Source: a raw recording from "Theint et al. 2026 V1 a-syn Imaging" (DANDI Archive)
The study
Thy1-jRGECO1a mice were injected in primary visual cortex (V1) with alpha-synuclein pre-formed fibrils, which seed aggregates like those in Lewy body dementias, or with a control solution. They were imaged awake through a cranial window over the following months, to ask how cortical alpha-synuclein pathology affects spontaneous and visually evoked activity.

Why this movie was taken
It is one of many recordings in the collection, not chosen for what it shows, and may be uneventful. Male mouse 122, awake and head-fixed before a black screen, 7 months after injection; the file does not say which injection. Two-photon imaging in upper-layer V1, 200 µm deep. jRGECO1a brightens in neurons and their processes when they fire; it does not report aggregates. Left: fluorescence, fixed contrast. Right: same field, dF/F over each pixel's 30th percentile in this clip, smoothed, black 0% to white +60%; faint flickering grain is photon noise. Clip 0 to 59.6 s, 150 frames about 0.4 s apart, each averaging 4 raw frames (10 Hz; raw frames 159-758 of 3000), so fast events are blurred. Pixels 1.1 µm. Rigidly aligned; motion in depth remains; bleaching uncorrected. No stimulus times.

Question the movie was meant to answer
What spontaneous calcium activity, if any, occurs in this field, where and when?

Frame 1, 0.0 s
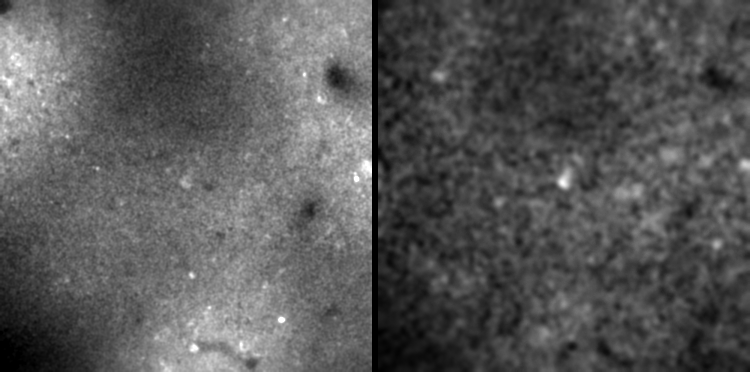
This is upper-layer visual cortex of an awake mouse, where pyramidal neurons sit in a dense neuropil of dendrites and axons. When a neuron fires, voltage-gated channels admit calcium, which binds jRGECO1a and brightens it. The signal then clears quickly: in V1 neurons of Thy1-jRGECO1a mice under anaesthesia it halves in about 110 to 180 ms, and in virally labelled neurons in about 390 ms (PMC6181368, PMC4846379), so a brief burst may fill only one or two of these frames. Even before a black screen, V1 is driven by recurrent input and by changes in arousal and movement. In other work, alpha-synuclein fibrils recruit the neuron's own protein into aggregates and cortical dendrites lose spines (PMC5412764), and the study asks whether such pathology alters activity. This mouse's injection is unknown, so nothing here can be assigned to pathology.

At the start, the network is already engaged: neuropil calcium is raised by roughly 15% over its baseline across most of the field, which suggests input shared by many dendrites and axons. One small structure near the centre stands well above this and coincides with a faint, cell-like patch in the fluorescence, so it is probably a soma or thick dendrite with raised calcium. Weaker spots to its right and at the right edge may be other cells or processes, but one frame cannot separate them from noise or movement in depth. The sharp puncta that are bright only in raw fluorescence are probably lipofuscin or indicator trapped in lysosomes, which jRGECO1a is known to form (PMC4846379). The dark round gaps are probably blood vessels, and the broad dim zone probably the shadow of one above.

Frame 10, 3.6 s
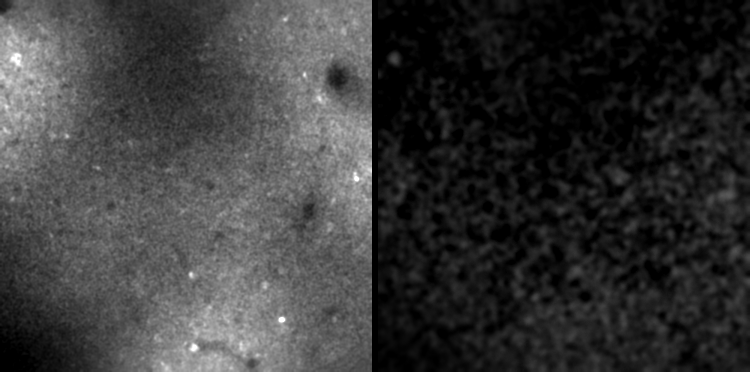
The local network fires in brief, scattered bursts, then falls quiet. The central structure's signal is gone by 0.8 s, consistent with a short calcium transient. By then a soma-sized spot below centre and another in the upper-left patch have brightened; both fade within about a second.

The clearest event comes at 2.4 s. That upper-left spot brightens again beside a close neighbour, a third spot appears nearby and a weaker one further down the left side, while the surrounding neuropil rises diffusely, most strongly on the left. The spots are probably somata or thick dendrites, and the neuropil rise probably sums many dendrites and axons sharing synaptic drive, perhaps from a recurrent burst or an arousal shift.

By 3.2 s this has subsided, and at 3.6 s the neuropil is lower still, with only the upper-left neighbour faintly bright. Reduced shared input could explain the drop, but movement in depth could contribute to such field-wide changes.

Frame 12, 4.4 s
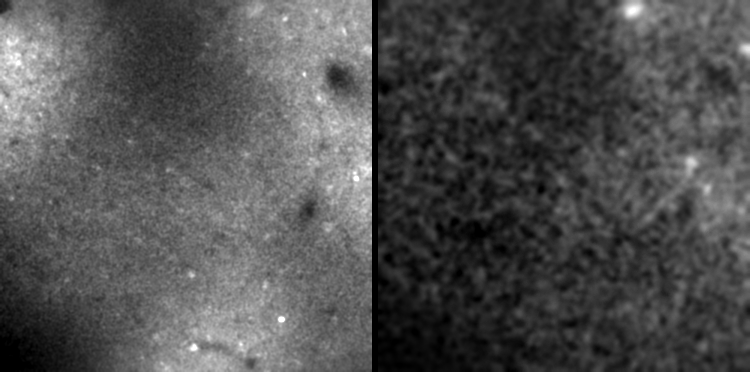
The network becomes active again, and the activity has moved to the other side of the field. The neuropil first recovers broadly at 4.0 s, when a cell at the top edge begins to brighten. By 4.4 s that cell is strongly active, another structure lights up at the upper right edge, and two smaller spots appear in the right-hand neuropil. The neuropil there stays raised while the left side dims, and the upper-left neighbour has faded, so different local groups are probably being driven in turn.

A thin, straight process runs obliquely from near the larger of the two smaller spots. It is probably a dendrite filled with calcium by back-propagating spikes or local synaptic input, though one frame cannot show that it belongs to that spot.

Some raw puncta, including a bright one at upper left, also dim by 4.4 s. Because lysosomal puncta should not follow firing, a small depth shift may contribute to the weaker changes.

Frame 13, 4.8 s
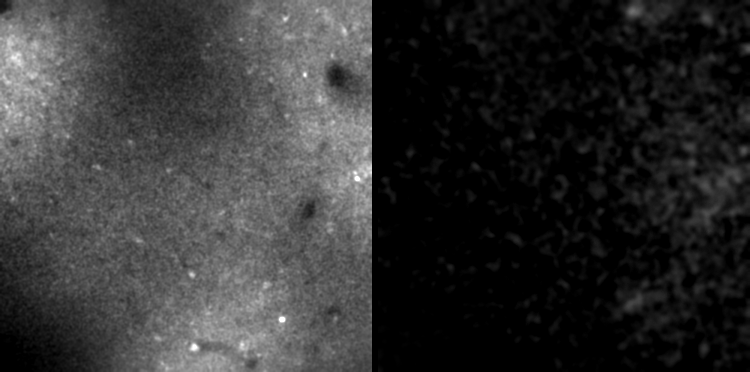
The network loses most of its shared calcium within a single 0.4 s step, probably because common drive stops. Whole-field fluorescence falls by about 12%, the top-edge cell drops to a faint remnant, the two right-hand spots and the oblique process vanish, and the neuropil sinks to or below baseline across most of the field, keeping a weak rise only on the right. This is fast, but the indicator can follow it: with a half-decay of roughly 110 to 390 ms in mouse V1 (PMC6181368, PMC4846379), clearance after firing ends can remove half or more of a signal between frames. That the right side, which was most active, is the last to empty also suits calcium clearing.

A shift of the brain in depth is the main alternative, since fine details such as a short process at left-centre and a small vessel-like gap at lower right do change. However, the tissue's fine structure matches the previous frame at least as well as it does across quieter steps, and the steady bright puncta do not dim with the field, as a drop in illumination would make them do. Movement may therefore contribute but is not needed to explain the fall, and the earlier suggestion that local groups are driven in turn remains open.

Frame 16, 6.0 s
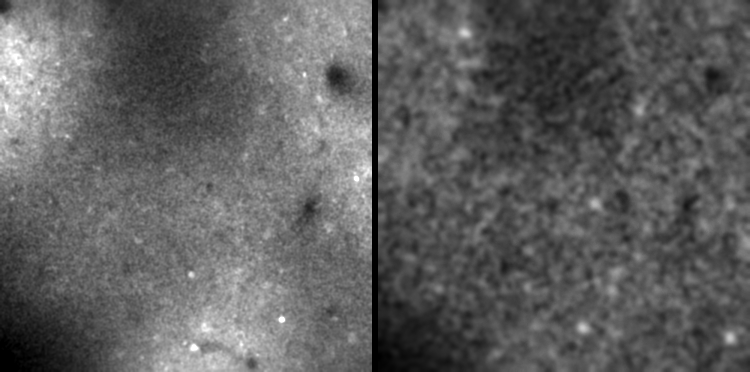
The network swings from its quietest state so far into a field-wide rise in activity. The neuropil reaches its low at 5.2 s, begins to recover at 5.6 s and is raised almost everywhere by 6.0 s, least in the vessels and shadowed zones. Such breadth suggests drive shared by many dendrites and axons, perhaps recurrent input or a change in arousal or movement, which these frames cannot distinguish.

Several cell-sized structures stand above this rise. Two in the lower field and one at upper left are faint at 5.6 s and clearly bright at 6.0 s, when another appears near the centre; these are probably somata or thick dendrites firing in the same episode.

The tissue's fine landmarks look similar at 5.2 and 6.0 s, the dimmest and brightest moments. Depth movement is therefore unlikely to explain the whole swing.

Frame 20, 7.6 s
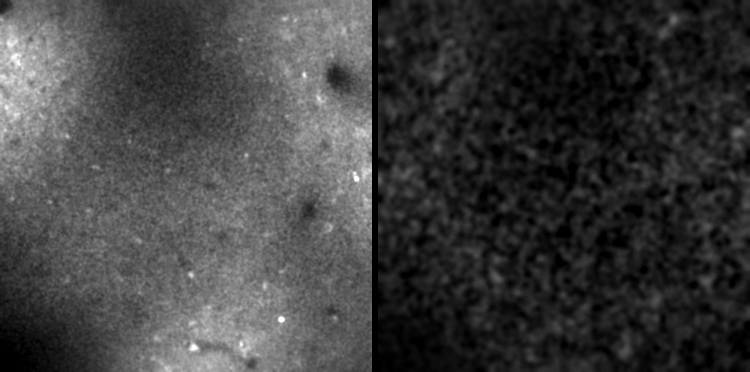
The shared activity peaks, holds for about a second and then drains away. At 6.4 s the neuropil is still raised nearly everywhere, and a cell at the right edge, faint at 6.0 s, reaches its peak. It is weak at 6.8 s and no longer clearly distinct by 7.2 s, a short calcium transient. The two lower-field cells end separately: one is gone by 6.4 s, while the other, nearer the lower-right corner, peaks then and is gone by 6.8 s. A different spot, at lower left, appears only at 7.2 s, so cells join the episode at different times rather than firing as one.

The neuropil weakens first on the right, at 6.8 s, and stays higher on the left until the final, steeper drop. By 7.6 s it is low but still above baseline over most of the field, so shared drive is waning rather than absent. High phases near 2.4, 4.4 and 6.0 to 6.4 s hint at recurring drive roughly every two seconds, but three are too few to establish a rhythm.

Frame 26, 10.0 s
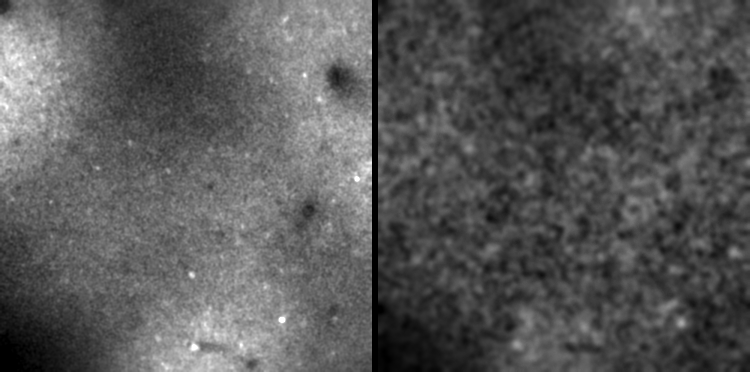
The network falls silent for about a second, flickers weakly, and is then recruited again across the field. Neuropil calcium drops by 8.0 s to or below baseline nearly everywhere, which means low activity rather than none. It recovers weakly at 8.4 s, when two cell-sized spots right of centre brighten. One persists faintly at 8.8 s as the neuropil sinks again, so it is probably a local transient outlasting the shared signal.

From 9.2 s a spot in the lower right brightens and activity returns in patches. By 9.6 s the neuropil is raised broadly, with short processes, probably dendrites, bright at left-centre. They fade by 10.0 s, while lower-field spots persist and the neuropil stays high. Fine landmarks change little during the 9.2 to 9.6 s rise, favouring shared drive, but some puncta change by 10.0 s, so depth movement may affect that frame.

The long gap since 6.4 s, broken only by the weak 8.4 s recovery, weakens the two-second rhythm suggested earlier.

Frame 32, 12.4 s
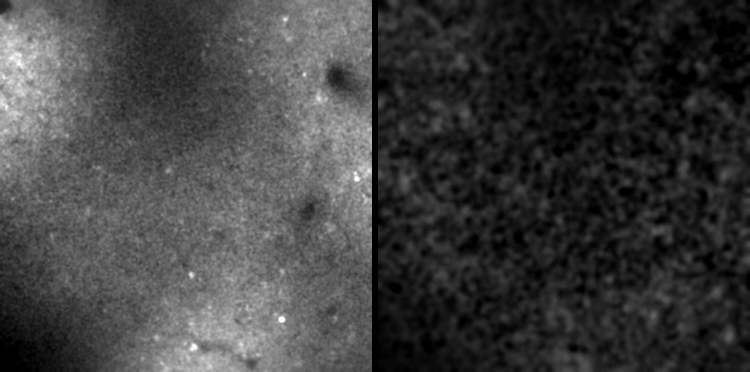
The network stays active for over two seconds while different cells fire, then abruptly goes quiet. Neuropil calcium remains high through 10.8 s, so this episode outlasts the 6.0 to 6.4 s one, suggesting sustained shared drive. Within it, a spot right of centre is bright only at 10.4 s. At 10.8 s a cell near the lower-right corner, visible as a soma-like patch in the raw fluorescence, and a spot at upper left become prominent. The corner cell occupies the same site as one that fired at 6.0 to 6.4 s. It fades through 11.2 and 11.6 s and brightens again at 12.0 s, so it is probably one neuron bursting repeatedly.

As the neuropil subsides at 11.2 s, several lower-field spots still light up, so local firing need not follow the shared signal. After a modest recovery at 12.0 s, calcium falls across the field by 12.4 s. Major vessels and the brightest puncta stay recognisable, and a halving in 0.4 s is within the indicator's clearance rate, so a real loss of drive is the simpler reading.

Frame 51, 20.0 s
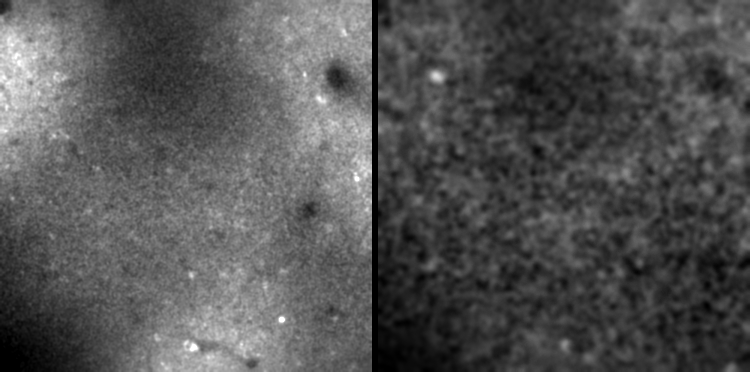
The network empties completely, then passes through a run of moderate shared episodes with individual cells firing along the way. Neuropil calcium is at or below baseline everywhere at 12.8 s, its lowest so far. It climbs from 13.2 s to a broad, well-raised level by 14.4 s, holds through 15.6 s, collapses at 16.0 s and is back by 16.4 to 17.6 s. It sags at 18.0 to 18.4 s, and by 19.6 to 20.0 s the field is broadly recruited again. Drive therefore seems to come in irregular bouts of one to two seconds.

The lower-right corner cell, undetectable at 13.6 s, fires again at 14.4 to 14.8 s. The strongest local event so far belongs to a left-side cell, which jumps at 17.6 s and fades over 18.0 and 18.4 s as calcium clears. A lower-field cell lit with it lies at the site of the 0.8 s spot, so it has probably fired before. Several smaller upper-left spots flash at 18.0 s as the shared signal falls, and one upper-right cell is active from about 18.0 to 18.8 s while neuropil is modest. By 20.0 s a different upper-left cell is bright, so active cells keep changing.

The brief right-side spot at 13.6 s could be a firing cell or a structure moving through focus.

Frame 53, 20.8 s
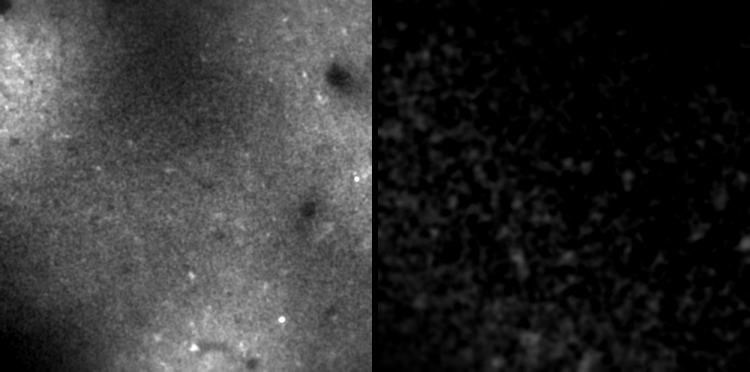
The network holds its shared activity for one more moment, then drops into a field-wide trough. At 20.4 s neuropil calcium is still high almost everywhere, with the left and lower tissue now as raised as the right, so the drive probably still engages many dendrites and axons. The firing cells have changed again: the upper-left cell is fading, while a right-edge cell, over a small raw patch, and a spot left of centre are bright. The right-edge cell lies at the site that fired at 6.4 s, so it is probably the same neuron taking part in another shared episode.

By 20.8 s the left-centre spot is gone, the right-edge cell is down to under half its peak, and the neuropil is at or below baseline over most of the field, most completely at upper right. About 60% of the neuropil signal clears in 0.4 s, which jRGECO1a can follow if drive stops abruptly. A patch becomes clearer beside the small right-side vessel, so slight depth movement is possible, but the vessels and steady puncta otherwise hold their place and brightness, favouring a real pause in drive.

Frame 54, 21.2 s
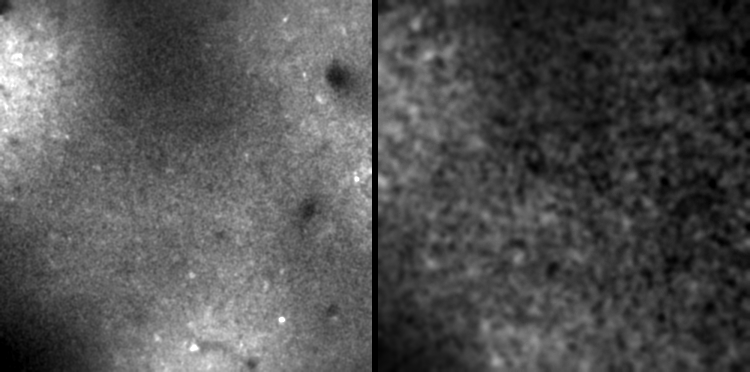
The network is recruited again within 0.4 s, and unevenly. Neuropil calcium rises by about a fifth of baseline in the left and lower-left tissue but only about half as much at upper right, so the renewed drive probably reaches one side of the local network more strongly than the other. A fast rise is well within the indicator's reach, because jRGECO1a brightens faster than it fades.

Movement in depth could help tilt the pattern, but the steady puncta keep their brightness across the step, the patch beside the small right-side vessel is still present, and the vessels keep their outlines, so tissue simply returning to an earlier depth is not a sufficient explanation.

No cell fires strongly above this rise. The two weak spots at upper left coincide with small raw puncta that also brighten, which a cell with raised calcium or a structure moving into focus could both produce. The right-edge cell keeps fading, consistent with its burst having ended.

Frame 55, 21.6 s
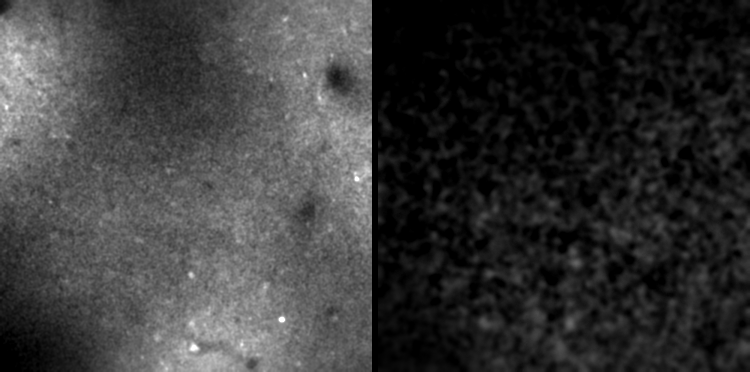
The shared signal collapses for a second time within a second, and unevenly, so the network is probably being driven in short, interrupted bursts. Neuropil calcium falls from about a fifth above baseline to baseline at upper left and drops in the lower left, while the lower right keeps a faint rise and the upper right changes least. A little under half of the field's signal is lost in 0.4 s, within the clearance rate of jRGECO1a, so the high, low, high, low sequence since 20.4 s does not by itself require movement.

The side that loses most has switched, from upper right at 20.8 s to upper left now. Regional groups dropping out at different times could produce this, as could rocking of the tissue. Some local details do change, with the rounded patch below the upper-right vessel becoming smaller and elongated, but the change in landmarks is no larger than across many quieter steps.

No cell clearly fires; two faint lower-field spots lie near raw puncta and cannot be assigned to bursts.

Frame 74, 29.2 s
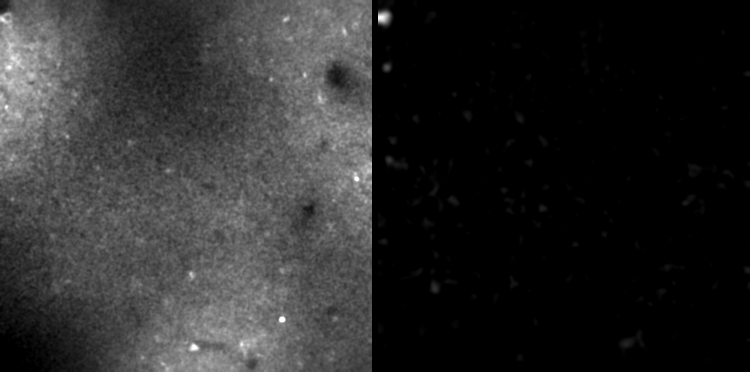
The network rises and falls several more times, then drops to its deepest trough so far and only partly recovers. Neuropil calcium rebounds broadly at 22.0 s, when a right-side cell fires. By 22.4 s the left-side cell that fired at 17.6 s is bright again, probably one neuron bursting repeatedly. The shared signal shrinks to mainly upper left at 22.8 s, returns at 23.6 s, nearly vanishes at 24.4 s and rises again at 25.2 to 25.6 s, first on the right and then almost everywhere. Several cell-sized spots stand out at 25.6 s, including upper-left, left-edge and lower-field ones, probably somata or thick dendrites firing during shared drive.

Calcium then drains over about a second. By 26.8 to 27.2 s it is at or below baseline nearly everywhere, while the main vessels and brightest puncta persist, so a real loss of drive is likely. A weak recovery at 28.0 to 28.8 s begins with two left-edge spots at the sites seen at 25.6 s, which may be firing again.

At 29.2 s the neuropil is again almost silent. The bright upper-left corner spot was already strong at 28.8 s, so it lasts longer than one frame. It may be a firing cell, but it borders a dark gap, where a slight tissue shift could mimic a transient.

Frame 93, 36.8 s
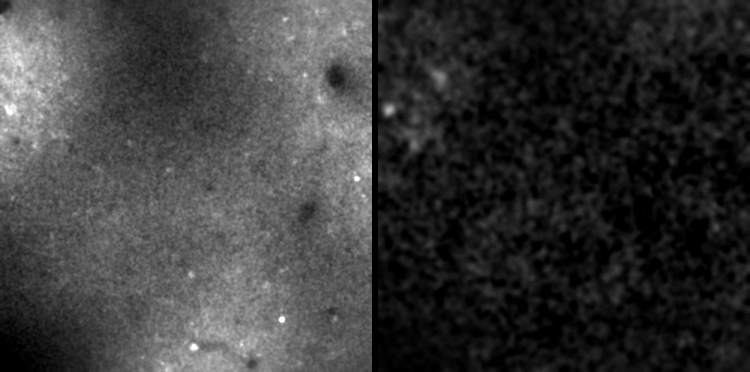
The network alternates between near silence and weak shared activity, then becomes locally active at upper left. The corner spot dims at 29.6 s and is nearly gone by 30.0 s while the neuropil stays silent, a decay more like a transient clearing than an instant loss, though tissue shift remains possible. Neuropil calcium rises broadly at 30.4 s, and a lower-field cell peaks at 30.8 s at the site that fired at 25.6 s, probably the same neuron. The shared signal weakens to mainly the right side by 31.6 s and is at or below baseline almost everywhere by 32.8 s. It recovers by 34.4 s, most on the left, but stays below the levels of the earlier strong episodes, suggesting modest shared drive.

At 35.6 s the right-side neuropil falls while an upper-left spot and its weaker neighbour brighten within a raised patch of neuropil. A close neighbour joins at 36.0 to 36.4 s, when the rest of the field is nearly silent, and by 36.8 s another upper-left cell lights at the site that was bright at 20.0 s. These are probably somata or thick dendrites firing in a staggered sequence within one neighbourhood.

The brightest structure at 36.8 s, near the left edge, has been building since 35.6 s. A cell firing repeatedly or a structure drifting slowly into focus would both look like this.

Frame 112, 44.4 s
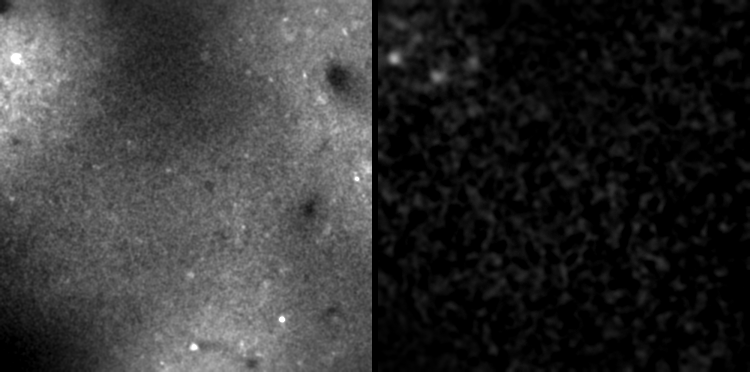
The network makes one more sustained shared rise, falls silent, then becomes active in a small upper-left group while most of the neuropil stays low. Neuropil calcium is weak at 38.0 s, rises broadly at 38.4 to 38.8 s, dips at 39.6 s and is raised again at 40.0 to 40.4 s, so drive comes in two linked bouts. An upper-right cell fires sharply at 38.4 s and fades over the next two frames. At 40.4 s the lower-field cell that fired at 25.6 and 30.8 s lights again, each time as neuropil calcium is raised, so it is probably one neuron recruited with the shared activity. By 40.8 to 41.2 s calcium is at or below baseline everywhere; the main vessels and brightest puncta persist, so a real loss of shared drive is likely. Recovery from 41.6 to 43.2 s is weak and fades again.

By 44.4 s three upper-left spots are bright. The middle one occupies the same site as spots seen at 20.0 and 36.8 s and was gone in between, so it is probably one soma or thick dendrite firing repeatedly. The outermost toward the upper right lies where a spot lit at 2.4 and 22.0 s. The brightest matches a prominent rounded structure in raw fluorescence whose contrast has come and went through the clip, so it may be a structure moving through focus rather than a firing cell.

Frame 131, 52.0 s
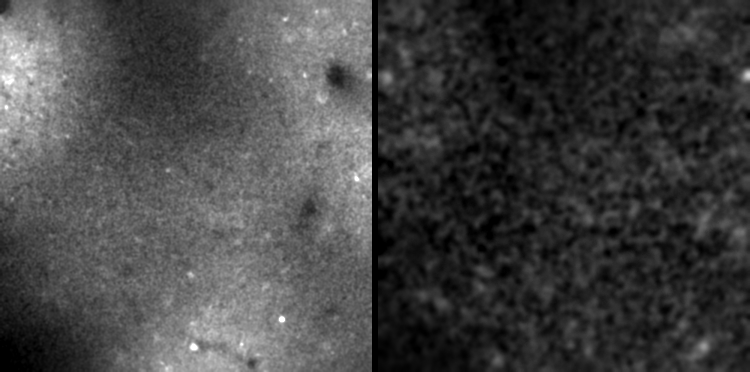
The network is recruited in brief, separate episodes between deep troughs. An upper-right cell fires at 45.2 s while the neuropil is still low, at the site that fired at 38.4 s. The whole field then rises at 45.6 s, most on the upper right, with scattered cell-sized spots. This lasts one frame: by 46.0 s most of the shared signal has gone, with weak, patchy remnants on the left at 46.8 to 48.0 s, and by 48.8 to 49.2 s the neuropil lies at or below baseline everywhere, its deepest trough so far. Even steady puncta have dimmed by around a tenth since the start, so bleaching or a slow drift probably deepens these late troughs.

At 50.0 s activity returns, strongest at upper right, and a right-edge cell fires at the site seen at 4.4 s. At 50.8 s a left-edge spot coincides with a small ring in raw fluorescence, probably a soma with its nucleus dark; it is gone by 51.2 s, and its site also lit at 25.6 s, so it is probably one neuron firing again.

By 52.0 s the neuropil is raised broadly once more. Another right-edge cell is strongly active, and a spot in the lower right appears well apart from the corner cell that fired earlier, so it is probably a different neuron.

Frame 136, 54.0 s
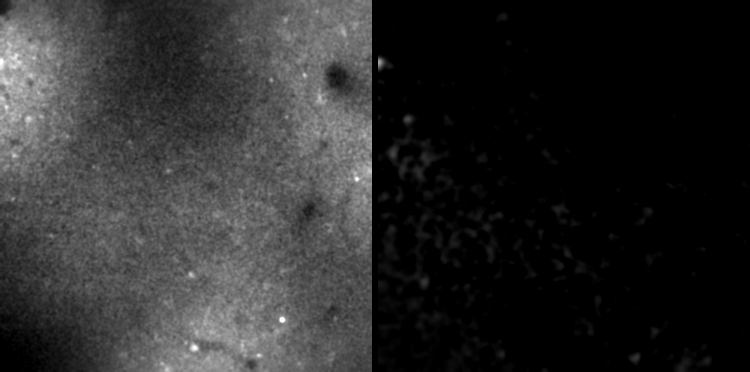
The network's activity shifts to a local upper-left group, then calcium falls abruptly across the field. At 52.4 s the right-side neuropil weakens, the right-edge cell fades to about a third of its peak as its transient clears, and several upper-left spots brighten. Two persist to 52.8 s as one fades slightly and the other strengthens, and a new neighbour appears, so these are probably somata or thick dendrites firing at staggered times amid locally raised neuropil.

By 53.2 s the cluster is nearly gone although the neuropil is moderately raised almost everywhere, including the right. At 53.6 s the signal drops to or below baseline in the upper tissue, lingering faintly below, and by 54.0 s mainly at lower left. Shared drive has probably ceased, since this rate is within the indicator's clearance, but the lower vessel is less distinct at 53.6 s and the patch below the upper-right vessel changes shape, so depth movement may sharpen the fall. The spot at the left edge at 54.0 s matches a raw punctum cut by the border and may be a firing cell or a structure shifting into view.

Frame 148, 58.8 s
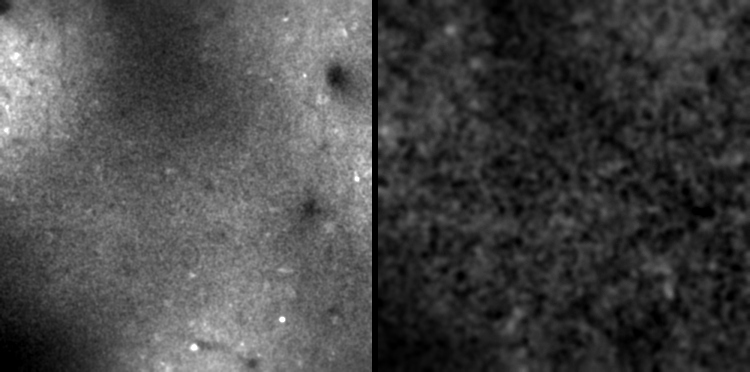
The network makes two weak recoveries, then is recruited across almost the whole field. Neuropil calcium rises in patches at 54.8 s, mostly in left and lower-central tissue, stays weak through 56.0 s and is nearly silent at 56.4 to 56.8 s. A second weak recovery at 57.2 to 57.6 s sinks by 58.0 s, and calcium then rises broadly at 58.4 to 58.8 s. The bright landmarks change little as this last rise completes, so shared drive is the likely cause. A rise this late argues against bleaching as the main cause of the recent troughs.

One upper-left spot, faint at 55.6 s, stays visible through the trough, is clearest at 58.0 s and stands only slightly above the neuropil at 58.8 s. It lies at the site that lit at 2.4, 22.0 and 44.4 s. Its persistence there makes noise unlikely; it may be a soma or dendrite firing repeatedly, although a structure held in focus is possible. The brighter upper-left spot at 57.2 s is the rounded raw structure also prominent at 44.4 s, whose contrast comes and goes without following the neuropil, so it probably moved into focus.

